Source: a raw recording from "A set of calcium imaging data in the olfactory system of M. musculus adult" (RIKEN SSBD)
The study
In vivo two-photon GCaMP imaging of the adult mouse olfactory system, covering sensory neuron cell bodies, their axon terminals in glomeruli, and mitral/tufted cell dendrites and cell bodies. The collection compares activity during nasal airflow (natural breathing, artificial sniffing or continuous flow) and during odors at several dilutions.

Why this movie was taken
It is one of a series of short scans of the dorsal bulb in an anesthetized mouse, labeled as mitral/tufted cell dendrites in glomeruli expressing GCaMP3 (brighter when calcium rises). No odor is listed; airflow condition and sniff times are unknown, and its exact purpose is not stated. Both panels show the same 509 x 509 µm field, 1.99 µm per pixel. Left: fluorescence, gray, lightly smoothed. Right: dF/F, 5 µm blur; black no change, red to yellow to white increases, blue to cyan decreases. Only 3 frames, 0.429 s apart (0.0 to 0.9 s). The baseline is the mean of these same frames, so colors are relative to them, not to rest. Detector offset was not subtracted; motion and bleaching were not corrected. The scan cannot resolve sniffs; flicker or banding may be aliasing.

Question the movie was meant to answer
Without a listed odor, does fluorescence in this field change between frames, and if so, where?

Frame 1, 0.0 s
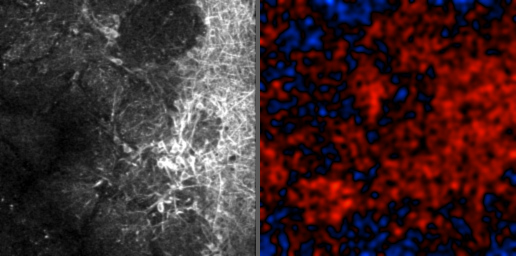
Mitral and tufted cells, the output neurons of the olfactory bulb, fill this field with GCaMP3-labelled processes. Each typically sends one apical dendrite into a single glomerulus, where its tuft receives glutamate from sensory axons sharing one odorant receptor, while lateral dendrites spread through the external plexiform layer and meet inhibitory granule cells. The bulb's curvature probably makes this optical section oblique: rounded glomeruli with faint dendritic tufts give way to a dense, criss-crossing meshwork that looks like lateral dendrites, with bright, ring-like somata, probably tufted cells, near the border. The large dark disc could be a glomerulus with few labelled tufts.

Nasal airflow alone can drive sensory neurons mechanically [PMC8007577], and ongoing network activity also moves calcium, so a scan without a listed odor asks whether these dendrites change spontaneously or with breathing.

At this moment calcium signal is about 5% above the three-frame mean across much of the meshwork, in a roughly 100 µm, glomerulus-sized patch in the dimmer region, and in a patch about 80 µm across that covers the smaller glomerulus beside the larger rounded one. Other areas sit slightly below the mean. The discrete patches could be tuft activity; the broad elevation could equally be shared dendritic calcium, early bleaching or slight movement. Because the baseline includes this frame, none of this establishes activation above rest.

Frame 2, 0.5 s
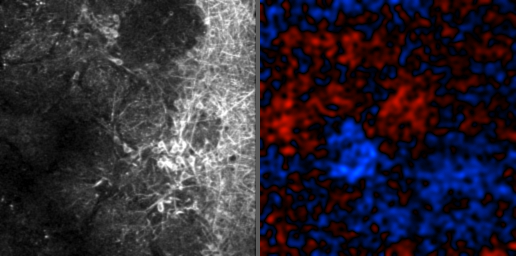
Neighbouring glomerular domains now diverge, which suggests that their mitral/tufted tufts receive separate inputs. The rounded glomerulus beside the bright somata, where dendritic branches are visible, was already slightly above the mean and now stands a little higher, near 4%, while most tissue around it dims. A roughly 100 µm, glomerulus-sized patch next to it falls from slightly above to about 6% below. A dim domain on the far side of that patch, away from the meshwork, rises to about 4% above. The first frame's two elevated patches have faded to the mean. A fall bounded this sharply between domains that hold or rise is hard to explain by bleaching alone. Glomeruli caught at different phases of airflow-driven or spontaneous input could produce it, with glutamate raising tuft calcium and extrusion lowering it. The falling patch need not be inhibited: it may simply be between transients.

The meshwork has lost its broad elevation, settling near the mean in its upper half and below it in its lower half. Lateral dendrites may share a falling calcium phase, but bleaching or a small focus shift fits too. Anesthetized rodents breathe at 2-4 Hz [PMC7378796], so one frame, scanned row by row over about 0.4 s, can span a whole breath, and the band-like boundary may reflect timing within the frame rather than anatomy.

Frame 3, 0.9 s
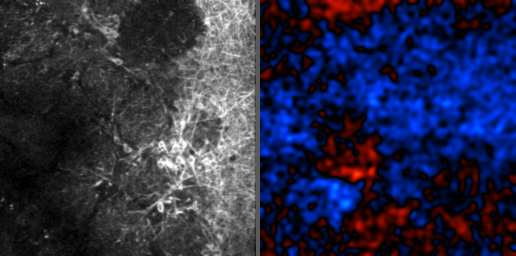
The glomerular domains change again, each in its own direction. The patch that had fallen at 0.5 s climbs back to about 3% above the mean, and thin processes along its edge brighten while the soma they border does not. The rounded glomerulus beside it drops to about 6% below. The dim-region patch, high at 0.0 s and near the mean at 0.5 s, also falls to about 6% below, so that domain has declined throughout, compatible with a decaying calcium transient. A domain at the edge of the field beside the dark disc does the opposite: below the mean in both earlier frames, it now rises to about 6% above. Two domains rise while much of the tissue dims, and the recovering patch does so while meshwork in the same scan rows falls, so row timing or bleaching alone cannot explain it. Separate sensory input to each glomerulus, driven by airflow or spontaneous firing, is the likeliest cause, though slight axial movement could contribute.

The meshwork splits into bands: its upper and middle parts fall, while its lower part returns towards or above the mean. That recovery weakens steady bleaching as the only cause and fits a shared fluctuation, perhaps breathing-linked, sampled at different moments down the frame. The rounded glomerulus falls partly with this band, so its drop is weak evidence for independent input.

Fluorescence therefore changes without a listed odor, but three frames cannot establish a rhythm or resting level.

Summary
Mitral and tufted cells collect sensory input in glomerular tufts and spread lateral dendrites through a network of inhibitory granule cells. GCaMP3 follows their calcium.

At 0.0 s, much of the probable lateral-dendrite meshwork, a glomerulus-sized patch in the dim region and a small glomerulus lay about 5% above the three-frame mean. At 0.5 s, the rounded glomerulus beside the bright somata stayed high, its neighbouring patch fell about 6% below, and the lower meshwork had dropped. At 0.9 s, that neighbour was mostly high again and a domain beside the dark disc had risen, while the rounded glomerulus, the dim-region patch and the upper-to-middle meshwork were low.

The dim-region patch went from high to near mean to low, compatible with a decaying calcium transient. Thin processes at the edge of the recovering patch brighten at 0.9 s while the adjacent soma holds steady, and fine structure elsewhere stays matched. This favours a local change over a shift of the whole focal plane, without excluding a small local one.

The field as a whole dims across the three frames. Other scans in this series also dim over their first second, so part of the decline probably belongs to the start of scanning, such as bleaching. Separate sensory inputs on top of a shared fluctuation remain plausible, but neither was shown directly.

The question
Partly answered. Fluorescence does change between frames without a listed odor. The clearest local changes are in glomerulus-sized domains: one falls at 0.5 s and recovers at 0.9 s, the adjoining dim-region patch is high at 0.0 s and low at 0.9 s, and the domain beside the dark disc rises only at 0.9 s. The rounded glomerulus is high at 0.5 s and low at 0.9 s, but its fall is partly shared with surrounding tissue. The meshwork changes broadly across the three frames.

The movie does not show that all of this is calcium, or that airflow drives it. Because deviations are measured from a three-frame mean, a low value in one frame forces higher values elsewhere. With breaths of 2-4 Hz in anesthetized rodents [PMC7378796], frames 0.43 s apart cannot give the true order of rises and falls.

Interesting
1. Adjoining patches follow different time courses, one declining and the other dipping and recovering. They could be glomeruli with separate inputs. In faster odor-free scans from this series, glomerulus-sized domains fluctuate near 2.8 Hz, and in the two with a strong rhythm neighbours differ in phase; a slow scan would turn that into apparently unrelated changes. Confidence is moderate that the difference is local, low to moderate that it is neural. Test with fast imaging, a calcium-insensitive red marker to expose motion, and glutamate-receptor block.

2. High and low bands cross the meshwork and move between frames, which could mean dendrites share a fluctuation faster than the frame interval. In other anesthetized and awake mice, broad mitral/tufted fluorescence follows breathing [PMC3610170]; blood flow or tissue movement could also produce bands. Confidence is low. Test with line scans alongside breathing records, then switch to continuous airflow through a tracheotomy.

3. The large dark disc, roughly 170 µm across, contains only faint processes although dense dendrites border it. It may be a glomerulus whose mitral/tufted cells express little GCaMP3, or whose tufts lie outside this plane, but it would be unusually large: the median effective diameter in mouse is about 78 µm [PMC12686850]. Confidence is low. A z-stack, vessel dye and olfactory marker protein staining of sensory axons would distinguish a glomerulus from other structures.

